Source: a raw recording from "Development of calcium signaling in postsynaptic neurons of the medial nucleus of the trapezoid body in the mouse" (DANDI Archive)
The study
The medial nucleus of the trapezoid body (MNTB) is an auditory brainstem relay of glycinergic neurons, each driven by a giant glutamatergic synapse, the calyx of Held. The authors image calcium in slices from mice aged one day to three weeks, spanning hearing onset (about day 12), while giving transmitter receptor agonists or trains of electrical stimuli.

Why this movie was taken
It is one of many recordings made to compare receptors and ages; nobody chose it for what it shows. Here AMPA, an agonist of AMPA-type glutamate receptors, is applied to a slice from a male mouse at postnatal day 7, before hearing onset. Widefield GCaMP fluorescence, brighter when calcium rises. Left: fluorescence, not bleach-corrected, fixed contrast. Right: dF/F against the first 40 s, roughly bleach-corrected; black -5%, dark grey no change, white +15%. 100 frames, about 6 s apart (every second raw frame), 0 to 595.1 s; pixels binned 4x4. Time and dose of application are not stored; no scale. Motion is uncorrected: paired light and dark edges suggest movement, slowly darkening cells may be bleaching, bands or uniform shifts may be optical.

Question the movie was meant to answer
Does calcium in MNTB cells change during a recording with AMPA application at this age, and if so when, in which cells, and for how long?

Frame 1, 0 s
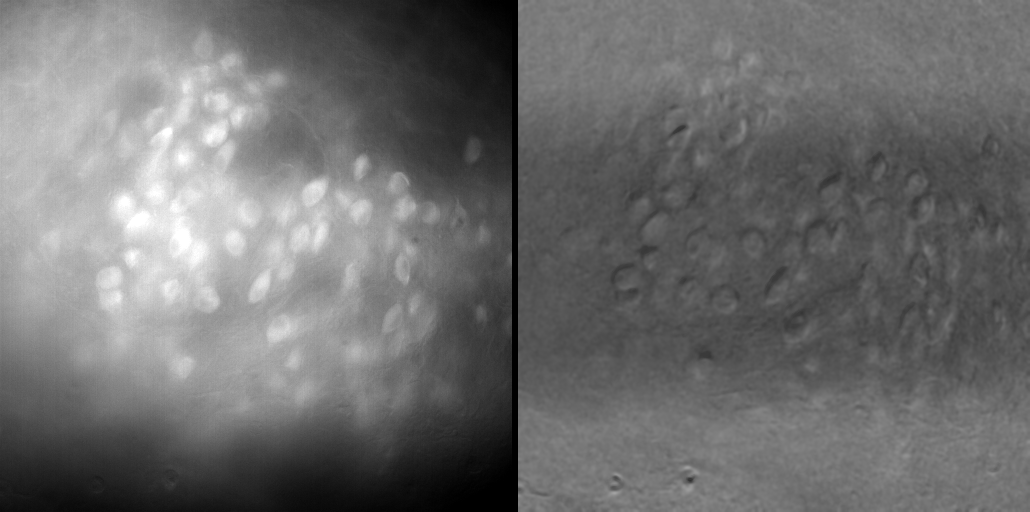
The MNTB principal neurons appear to be at rest: dozens of round or oval somata glow with steady-looking GCaMP fluorescence, but none stands out as a whole cell with raised dF/F. Their differing brightness probably reflects indicator expression and depth as much as resting calcium, and the diffuse glow between them likely comes from neuropil and out-of-focus cells. The crescents around many somata are paired light and dark edges, which point to slight tissue movement, and the broad dark band crosses cells and background alike, so it is probably optical.

In the intact brainstem, each principal neuron is driven by one calyx of Held, whose glutamate opens AMPA and NMDA receptors; the neuron then releases glycine onto other auditory nuclei. At P7 the calyx is still maturing, and the bursts that drive it before hearing onset originate in the cochlea, which a slice lacks. A quiet start is therefore expected.

AMPA bypasses the calyx, reaching receptors across the exposed membrane. From other work, calcium could enter through GluA2-lacking AMPA receptors and through voltage-gated channels opened by depolarisation; GCaMP reports only the sum. A genuine response should fill whole somata, and its duration would reflect both drug exposure and calcium clearance.

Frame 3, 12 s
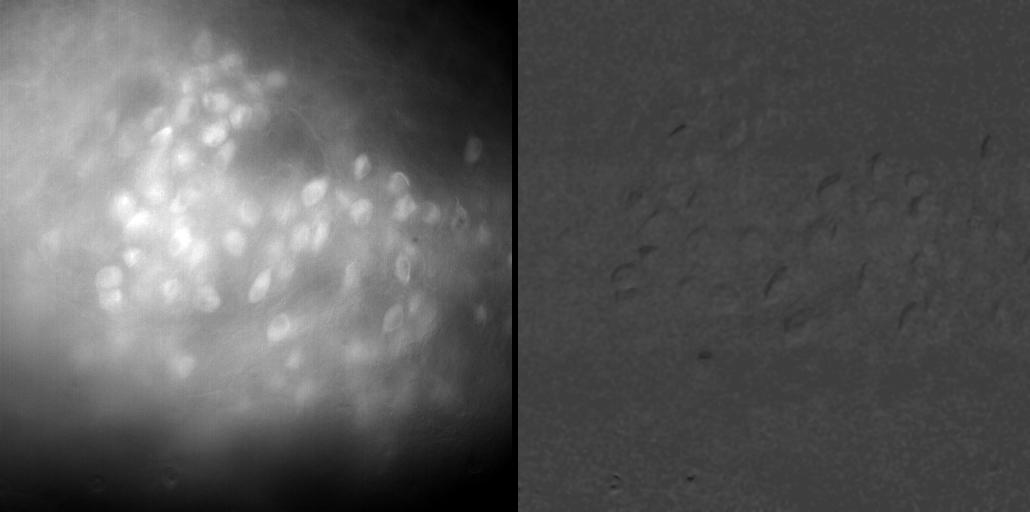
The MNTB neurons remain at rest: no soma brightens as a whole, and none rises or falls apart from its neighbours. The broad band seen at the start has gone and dF/F has evened out across cells, neuropil and cell-free background together between 6 and 12 s, which supports the earlier reading that it was optical rather than a wave of calcium. What remains are thin dark crescents on one side of some somata, so the tissue is probably still settling slightly.

Either AMPA has not yet reached these cells or it has not raised their calcium detectably. The steadiness also suggests that entry and extrusion of calcium are balanced, with no sustained spontaneous activity in the slice. Brief firing cannot be excluded, because a short transient could fall between frames 6 s apart or be too small to see. These frames also belong to the dF/F baseline, so small early shifts would be partly hidden.

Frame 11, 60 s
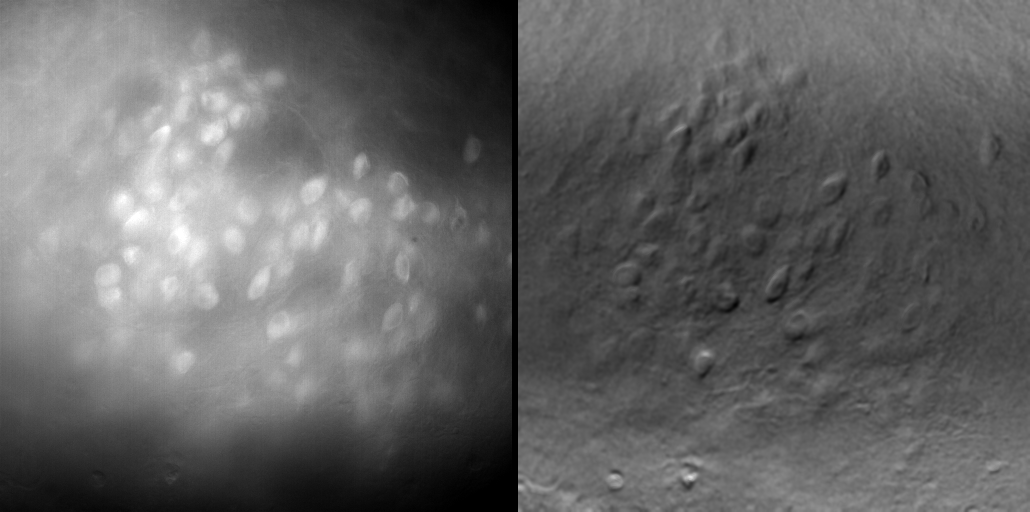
The MNTB neurons still show no shared calcium rise at 60 s. Between 18 and 30 s almost every soma gains a light edge and an opposing dark edge, and this relief deepens by 54 s, so the tissue is probably shifting sideways or in focus, perhaps as bath flow changes. Several central somata look slightly darker than baseline, but movement or bleaching explains that as well as falling calcium.

One soma low in the nucleus is the exception: it brightens gradually from about 30 s and looks somewhat brighter in raw fluorescence too. It may be an early calcium rise in a single neuron, but its dark lower border means displacement or refocusing is not excluded.

The brightening above and below the nucleus by 54 s crosses cell-poor tissue in broad bands, so it is probably optical, not neuropil calcium. If AMPA has arrived, most neurons are not yet responding detectably; a real response should lift many whole somata above their surroundings.

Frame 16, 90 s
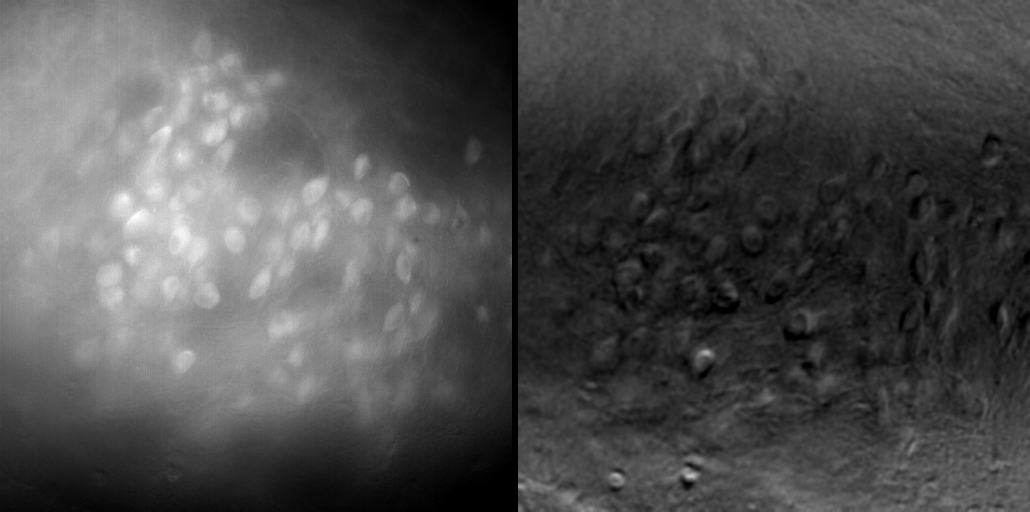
The MNTB neurons still show no shared calcium rise by 90 s; what changes is mainly the tissue around them. Little happens until 78 s. By 84 s the nucleus darkens, somata and neuropil together, and it is darker still at 90 s. A calcium fall in so many cells at once is unlikely, so this is probably a change in focus or in the light path.

Over the same frames, somata and fibre-like streaks at one lateral side of the nucleus gain dark edges facing its centre and light edges facing away, so that tissue has probably shifted outward. A flow change as drug solution enters could do this. Swelling of depolarised cells is possible, but the frames do not show it.

A few central somata look slightly lighter than their darkened surroundings, too weakly to call a response. The low soma stays bright without clearly rising further; its persistent dark border keeps displacement as likely as sustained calcium elevation.

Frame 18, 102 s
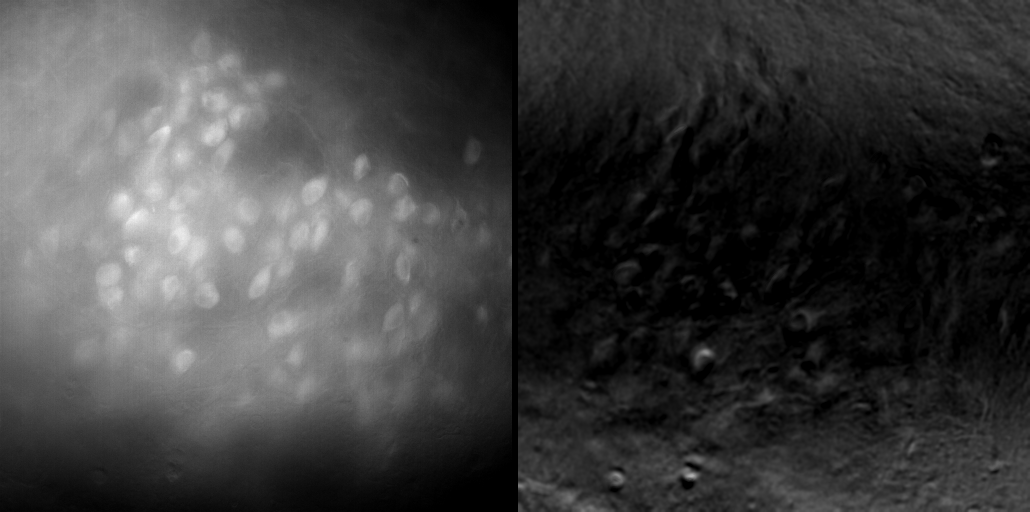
The MNTB neurons still show no shared calcium rise by 102 s; instead the whole field keeps losing signal. Somata and neuropil dim together at 96 s and again by 102 s, when parts of the nucleus reach the -5% floor of dF/F. The cell-poor tissue above and below dims by the same 2-3% over these frames, and only looks lighter because it started from a brighter level. A loss shared equally by cells, neuropil and cell-poor tissue fits a change in focus or light path better than a calcium fall. If AMPA has arrived, acidification or swelling of depolarised tissue could also dim GCaMP or alter scattering, but that would be expected to favour the neurons, and it does not.

The lateral somata lose most of their paired edges between 96 and 102 s, while oblique streaks strengthen in the upper nucleus. The tissue has therefore probably moved again, which argues against steady swelling as the cause of the lateral shift.

The low soma stays brighter than its surroundings without rising. Small responses elsewhere could now be hidden by the dimming.

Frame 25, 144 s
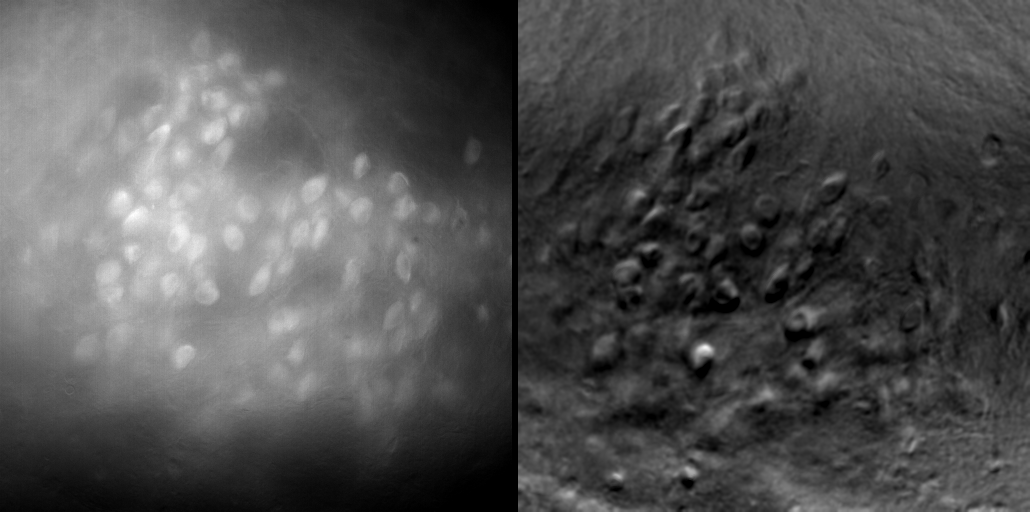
The MNTB neurons still show no shared calcium rise by 144 s; the nucleus instead recovers part of its lost signal. Dimming is deepest at 108 s, then somata and neuropil brighten together and steadily through 144 s, remaining below baseline. Cell-poor tissue within the same band of the field recovers with them, so the light path or focus probably changed. The dips at 120 and 138 s belong only to the strips above and below the nucleus; the nucleus itself does not take part, so they are optical. The recovery also argues against bleaching or lasting acidification as the main cause of the dimming.

As the signal returns, many somata show light upper and dark lower edges, strengthening from 114 to 132 s and then holding. The tissue has probably moved again and stayed displaced; calcium entering through AMPA receptors or voltage-gated channels should fill the somata more evenly.

The low soma is the brightest in dF/F and somewhat brighter than at 102 s. Its outline also becomes crisper while it travels upward, so sharper focus probably gives much of its gain, although a single-cell calcium rise is possible. AMPA's arrival remains unestablished.

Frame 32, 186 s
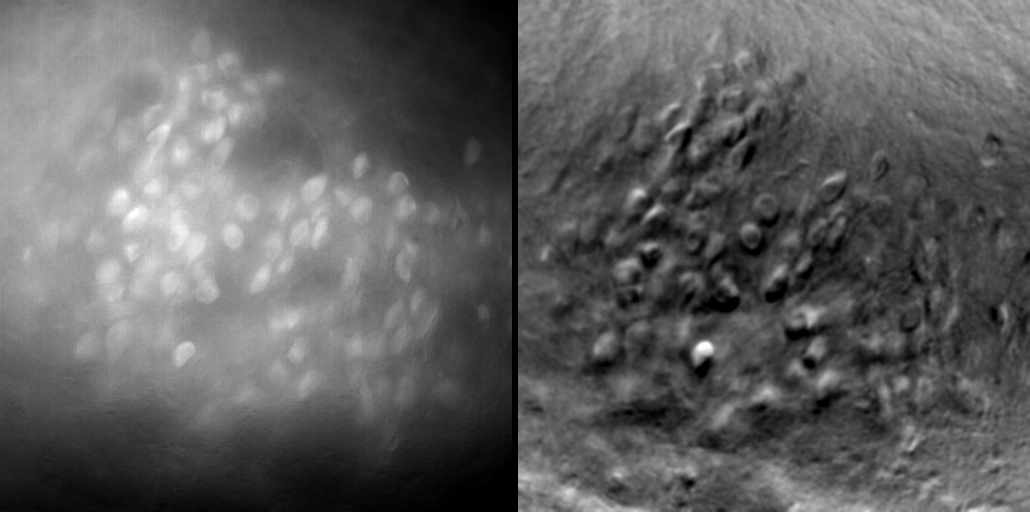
One principal neuron probably begins to raise its calcium: an oval soma in the centre of the nucleus, on its lateral side, gains about 2.5% over its surroundings between 150 and 168 s and stays raised to 186 s. The gain covers the soma without an equal loss beside it, and the neighbours do not follow. It is small, so refocusing is not excluded, but a step over a few frames held for half a minute would suit sustained calcium entry.

The other MNTB neurons show no shared rise. The nucleus gains only slightly through 168 s and then holds, still near or below baseline. From about 174 s the cell-poor tissue above the nucleus, and along the flank away from its lateral somata, brightens by 2-3% over several frames. This is slower and smoother than a lighting step, so calcium in neuropil or glia is possible, though a gradual focus change could do the same.

The somata keep nearly the same light upper and dark lower edges. The low soma becomes brighter and fuller in dF/F while its dark lower border deepens, as further displacement and sharper focus would produce; a sustained calcium elevation could add to it.

Whether AMPA has reached the tissue is not shown.

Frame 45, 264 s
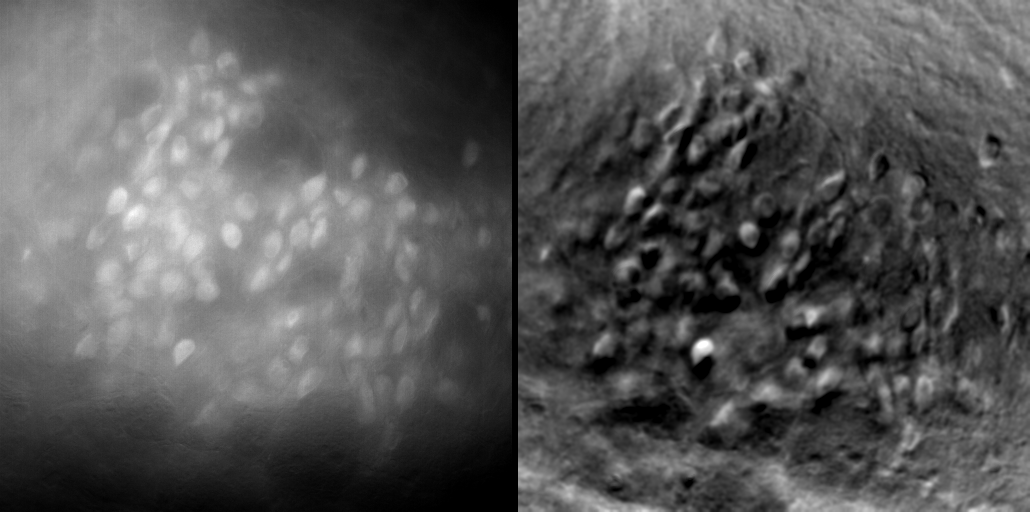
Principal neurons now raise their calcium one after another. The oval neuron that had gained slightly rises again, peaking at 204-210 s. The soma above and beside it flickers up at 192-198 s and partly falls back. A larger oval soma, just below the cell-free gap in the nucleus, jumps by about 6% of its surroundings between 198 and 204 s, then loses about half of that by 234 s. A small soma at the lateral edge rises at 210-216 s and is back by about 240 s. An elongated soma in the upper nucleus gains about 7% by 228 s and fades slowly; a fainter central soma gains about 3% by 240 s. The central neuron fills from about 228 s, is brightest near 252-258 s and remains raised at 264 s.

Each soma brightens as a whole, at its own time, beside neighbours that stay flat, and without growing sharper, so displacement or refocusing explains the set poorly. Abrupt onsets and falls over a minute or more suit depolarisation and calcium entry followed by slow clearance. The staggering could reflect uneven drug access or receptor density; AMPA is the likely cause, but its arrival is not recorded.

Tissue above and beside the nucleus brightens smoothly until about 210-216 s and then dims. It may carry neuropil or glial calcium; only the one-frame dips at 204 and 246 s there are clearly optical.

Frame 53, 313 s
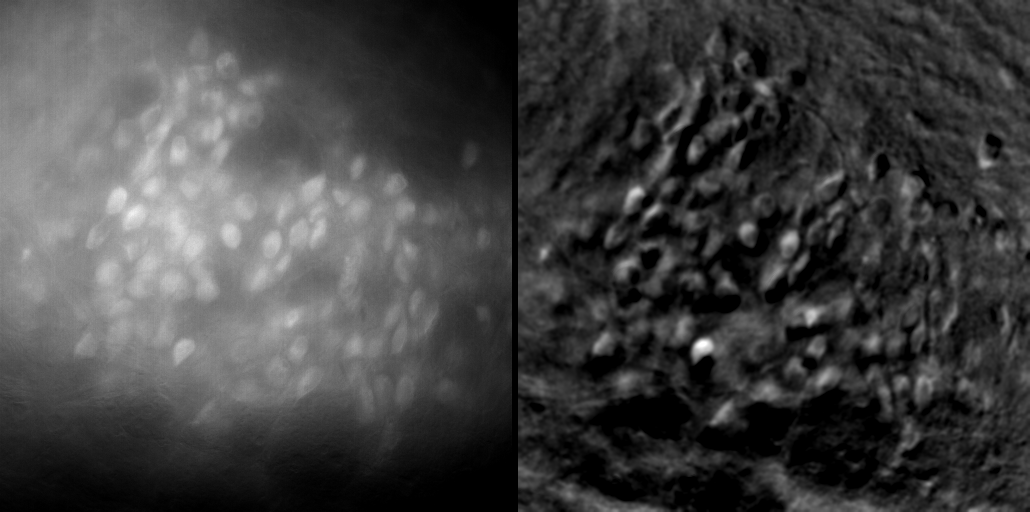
Another principal neuron holds a calcium rise while the central one begins to recover. The soma just lateral to the central neuron, the one that flickered up at 192-198 s, climbs slowly from about 250 s and levels off near 301 s, about 4-5% above its level before the climb, and stays there at 313 s although the tissue around it dims. I call the central neuron the first and this one the second from here on. The first is already less bright by about 277 s but remains above its surroundings, and the elongated upper neuron and the large oval one also keep part of their gain. The second soma does not sharpen as it brightens, so refocusing alone is an unlikely cause, although the adjoining oval soma blurs as it fades, so focus is drifting locally.

If real, calcium extrusion and uptake are starting to outpace entry in the first cell. Staggered rises could reflect uneven AMPA access or receptor density, but spontaneous activity would also fit.

Most other somata keep their paired edges. Cell-poor tissue above and below the nucleus dims gradually, with abrupt dips at 301 and 313 s that the nucleus does not share, which is probably optical. The low soma stays bright with no new rise.

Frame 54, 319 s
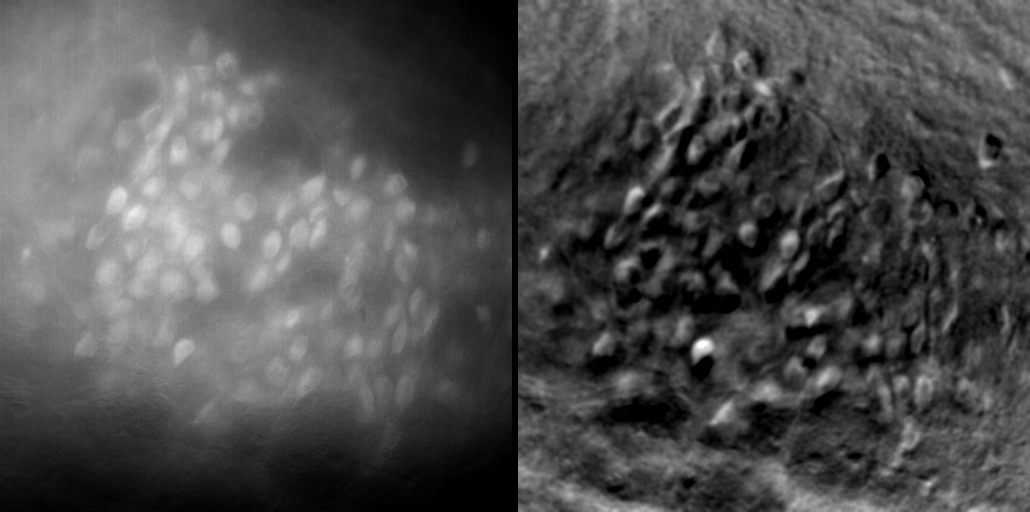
The MNTB neurons barely change between 313 and 319 s, and no new soma raises its calcium. The first and second neurons both remain above their surroundings, and the elongated upper soma and the large oval one also keep part of their earlier gain. The first looks slightly dimmer, but a single step cannot show faster calcium clearance. The second neuron's full elevation has now lasted roughly half a minute, which suits sustained calcium entry or slow removal better than one brief burst, although local refocusing is still possible. The low soma stays bright with its dark border, and the other somata keep their paired edges, so the tissue has not visibly moved.

The main change lies outside the cell clusters: cell-poor tissue above and below the nucleus brightens within one frame, reversing the abrupt dimming seen by 313 s. Such a quick reversal across tissue with few somata, which the neurons do not share, supports an optical cause rather than neuropil calcium or an AMPA response.

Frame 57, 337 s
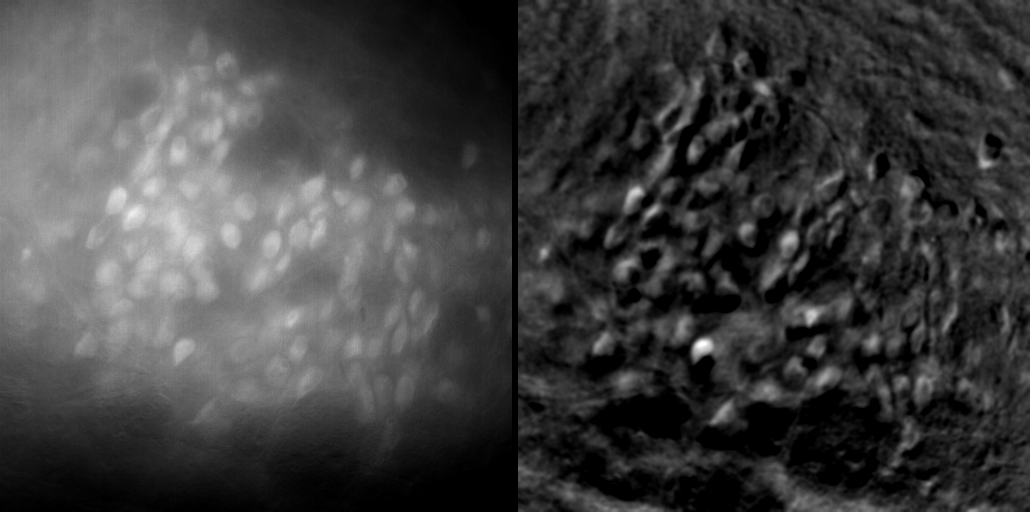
The MNTB neurons hold their calcium pattern through 337 s, with no new responders and no shared rise. The second principal neuron stays bright across its soma, so its probable elevation has now lasted about 50 s. The first remains modestly above its surroundings, without a clear further decline. If both signals are calcium, entry and removal are close to balance in these cells, as expected from sustained depolarisation or slow clearance rather than a single burst. A lasting change in focus at these somata could also look this steady. The low soma and the paired edges of the others are likewise unchanged, so the tissue has not visibly moved.

Cell-poor tissue above and below the nucleus stays nearly steady until 331 s, then dims abruptly by 337 s, while the nucleus darkens only slightly. This repeats the dip at 313 s, which reversed within one frame, so it is again probably optical and not a loss of neuropil calcium.

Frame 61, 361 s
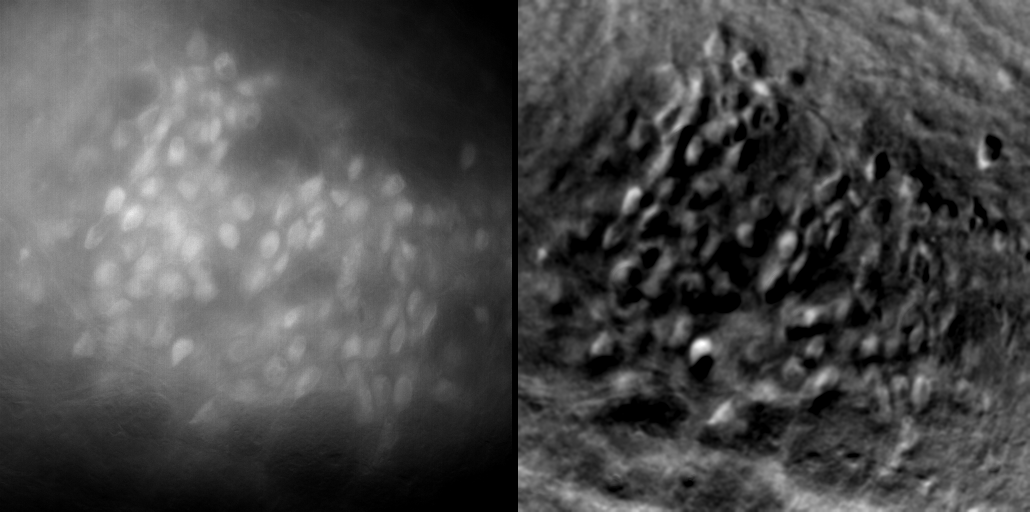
The first principal neuron is slowly recovering, while the second stays elevated. The first, central soma fades a little further from 337 to 361 s and still keeps a little under half of its peak gain over its surroundings. The second remains bright and full without measurable loss, so its probable calcium elevation has now lasted over a minute. If these are calcium signals, extrusion and uptake slightly exceed entry in the first cell, whereas in the second they still balance. The elongated upper soma also holds part of its gain. Part of the first cell's fading may come from a slight loss of sharpness, so clearance cannot be timed exactly from it.

No other soma newly fills, and the low soma keeps both its bright body and dark border. Recovery over minutes in some cells and none in a neighbour suggests that calcium entry or clearance differs from cell to cell.

Cell-poor tissue above and below the nucleus brightens abruptly between 355 and 361 s, reversing the dimming of 337 s. The somata do not share this step, so it is again probably optical, not neuropil calcium.

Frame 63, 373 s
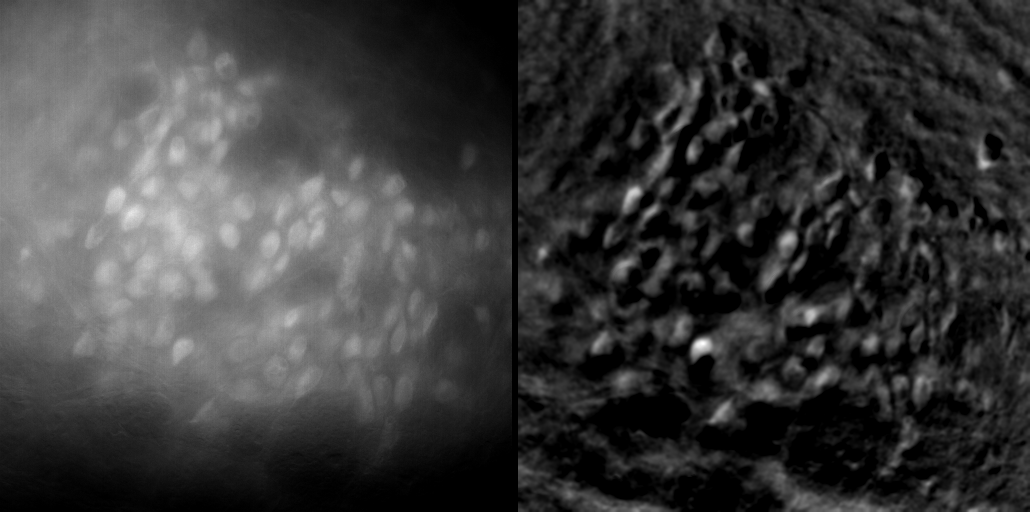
The MNTB neurons keep their calcium pattern through 373 s, with no new responders and no shared rise. The second principal neuron still fills brightly as the tissue around it darkens, so its probable elevation has now lasted over 80 s. If this is calcium, entry still nearly matches removal, which would suit maintained depolarisation or impaired clearance; a lasting focus change at that soma is not excluded. The first neuron shows no renewed rise. The low soma keeps its bright body and dark border, and the other somata keep their paired edges, so the tissue has not visibly moved by the end.

The cell-poor tissue is almost steady until 367 s, then dims abruptly by 373 s while the nucleus hardly changes. This is one more of the dips that have recurred since 120 s. Within the affected strips, bright and dim tissue lose nearly the same fraction, about 5%, and the nucleus is spared only because it lies between them. The step therefore follows position in the image rather than any tissue, so it probably reflects how the field is lit or read out, not neuropil calcium or AMPA.

